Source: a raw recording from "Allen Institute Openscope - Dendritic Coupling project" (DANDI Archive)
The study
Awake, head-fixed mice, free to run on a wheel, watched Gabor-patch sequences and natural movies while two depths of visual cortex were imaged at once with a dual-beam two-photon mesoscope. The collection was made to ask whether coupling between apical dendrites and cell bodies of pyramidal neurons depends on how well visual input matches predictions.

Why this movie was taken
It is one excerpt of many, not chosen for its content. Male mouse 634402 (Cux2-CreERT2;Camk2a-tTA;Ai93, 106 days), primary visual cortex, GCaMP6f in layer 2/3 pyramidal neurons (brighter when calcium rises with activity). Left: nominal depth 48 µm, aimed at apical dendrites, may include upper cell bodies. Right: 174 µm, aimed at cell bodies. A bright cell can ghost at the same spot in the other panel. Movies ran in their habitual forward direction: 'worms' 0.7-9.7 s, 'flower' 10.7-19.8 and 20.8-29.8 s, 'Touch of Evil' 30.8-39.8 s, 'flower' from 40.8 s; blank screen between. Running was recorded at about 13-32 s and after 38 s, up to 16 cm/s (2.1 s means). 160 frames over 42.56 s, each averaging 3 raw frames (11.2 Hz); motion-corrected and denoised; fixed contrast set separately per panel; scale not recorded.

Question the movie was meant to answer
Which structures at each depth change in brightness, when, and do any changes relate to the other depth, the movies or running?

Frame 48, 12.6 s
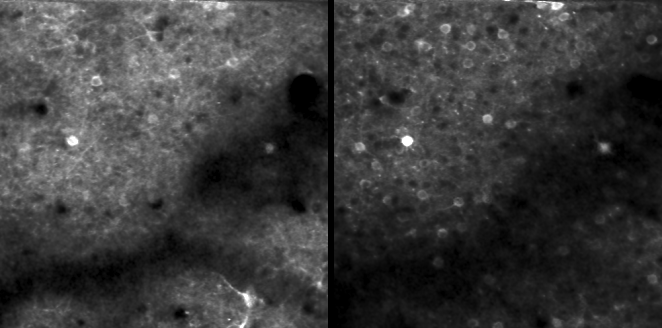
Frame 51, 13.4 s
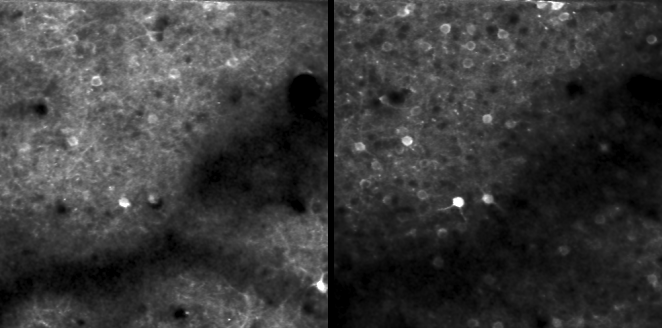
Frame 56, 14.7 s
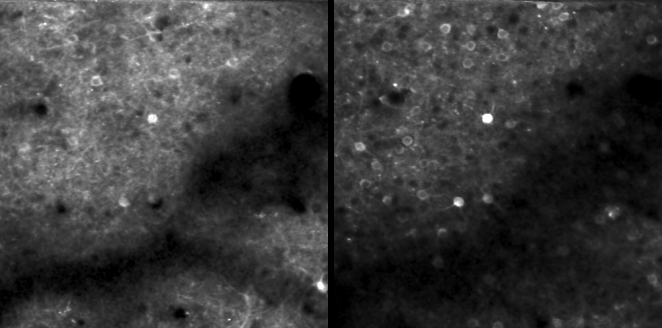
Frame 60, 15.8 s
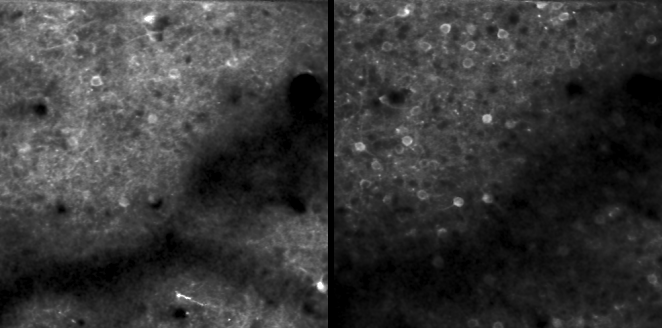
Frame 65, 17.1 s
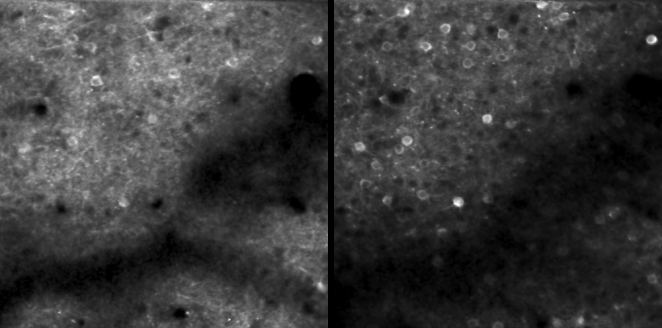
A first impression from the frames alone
The same shallow cell stays active more than twice as long on its second appearance, as running starts. Seen: the node is strong from about 2.4 to 3.7 s and nearly faded by 4.8 s in the first pass. In the second it lights at 12.8 s and is still clearly bright at 15.8-16.9 s, then gone by 18.2 s. GCaMP6f normally decays much faster, so renewed spiking or dendritic drive is likely. Start time is kept while duration grows, which suggests a timing set by the stimulus and a persistence set by state. Running was recorded from about 13 s. One pair of events cannot prove modulation by running.

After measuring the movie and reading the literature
Shallow neuron's second response lasts longer; running unproven
One shallow neuron in mouse visual cortex lit up twice at nearly the same delay after a film clip began, and the second time its activity was renewed for about four seconds instead of one or two, but one pair of events cannot show that running was the cause.

The test that would settle the running claim, many verified repeats of one film sorted by running and pupil, cannot be run here. What follows rests on one cell and one pair of events.

A compact upper-layer neuron at the right edge of the shallow plane fires twice, 1.7 s and 1.6-1.9 s after listed clip starts, and the second event is longer. The core saturates, so I used rim pixels that do not clip and the cell's faint copy in the deep panel. Half-maximum width grows from 1.04 to 3.5-4.0 s on the rim and from 1.06 to 3.24 s on the copy. The size of the change depends on threshold: the second is longer at every level, but at 10% of rim peak only 1.5-fold, and in the dendrite 1.7-fold at half maximum.

The long event is renewed activity: it ends with a 0.68 s fall, and deconvolution shows input continuing to about 16.9 s with separate bumps. The image is steady to 0.15 px. Averaging three frames and denoising may blur edges, but cannot make seconds.

Running is a weak cause. Only 1 of 14 matched cells, this one, lengthens by over 25% between clips 1 and 2. The cell is silent during faster running in clip 3, though that may be a different film. In another mouse, responses to listed repeats are not longer during running (0 of 15, 1 of 22). A node at the registered position, 27 days later, gives a roughly 2 s double-peaked event while still; its identity is inferred, and it is shorter than the long event. On the other side, long peaks are slightly commoner in running periods.

Ordinary variability is my best account. In a mouse that never ran, 13 of 128 matched cell-pairs change width at least 2.2-fold. Against it, none of those exceeds 3 s, so this event stays unusual.

Timing to the film is plausible but not secure. Clips 1 and 2 evoke similar population sequences (r 0.34-0.39), although listed as different films, and clips 2 and 3, both 'flower', agree poorly. The same measure finds listed repeats clearly in the still mouse, but fails to separate repeats from non-repeats in two other recordings. It therefore does not show that labels are wrong.

Episodes stable in time but variable in gain are published for natural movies (PMC8397750), and sustained responses during running for V1 (PMC11289260). The record reports nothing on this cell.

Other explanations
1) Running or arousal near 13 s prolongs this cell's response, about 22%. For: coincidence in time; published shift to sustained responses (PMC11289260); left-plane peaks longer than 2 s were 6 of 80 in running against 1 of 33 in still periods, right plane 4 of 97 against 1 of 46 (not independent, ghosts included, stimulus differs). Against: as above. One pair cannot decide; pupil not available.
2) The two clips were different films, as listed ('worms' then 'flower'), so duration reflects input, about 18%. For: the schedule itself. For a label doubt instead: clips 1 and 2 resemble each other more than clips 2 and 3, both listed 'flower' (left r 0.03, right 0.19). The replay measure works in the still mouse ('flower' repeats 0.43-0.58; other pairs 0.26 or less). But it is NOT reliable everywhere: in the running mouse rec_15984688, listed repeats gave 0.26 and -0.16 (clips 3-4) and 0.09 and 0.12 (1-5), while a listed non-repeat (1-3) gave 0.35 and 0.25; in area AM of mouse 634402, listed worms and flower gave 0.34 and 0.52, mainly at +1 to 3 s, above the listed repeat (0.12 and 0.22). So running, shared film structure or labels could each explain it. I do not claim a label error.
3) Slow decay after one saturating burst, about 3%: contradicted by rim, ghost and terminal fall.
4) Movement, focus, crosstalk or processing artefact, about 2%: shift at most 0.15 px, processes light with the soma, the right-panel copy is the weaker one. Three-frame averaging (0.27 s) and the authors' denoising could blur edges and widths by a sample or so, not make a 3-4 s difference. Display clipping flattens the core but not the rim.

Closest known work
PMC11289260 (opened by keyword), nearest for the claimed effect: mouse V1 spiking, locomotion shifts single neurons from transient to sustained (sustainedness index 0.32 still, 0.48 running). Same direction as the reader's idea; differs in moving dots, many trials, 1 s stimuli.
PMC8397750 (opened by keyword), nearest for the best account: L2/3 responses to repeated natural movies are sparse episodes, median about 0.6 s, stable in time and unstable in gain across weeks. Differs: GCaMP6s, weeks, gain not duration; it leaves open whether locomotion explains the changes.
PMC10860604, PMC10192216 (opened by keyword): related project, no matching result found.
PMC6974354, PMC8967903: abstract openings only, not opened.
Left as new: one unusually long episode in one shallow cell; no new principle shown.

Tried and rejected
Slow decay after a saturating burst, motion, duplicate frames, global brightness: rejected. General lengthening of matched cells in clip 2: not found (1 of 14; a check, replacing the coarser 21-peak count of a check, which included ghosts and one-sample widths). General lengthening under running in rec_15984688: not found. Best diagonal lag over the whole movie: uninformative. Population replay as proof of wrong clip labels: withdrawn, as listed repeats and non-repeats are not separated in two of the four natural-movie recordings. Simple label offsets: reasoned through, none established. Same cell in rec_15984038: 1.92 s at half maximum on never-saturated rim pixels (grey at most 239), shorter than the long event's 3.5-4.0 s, so it does not match it.

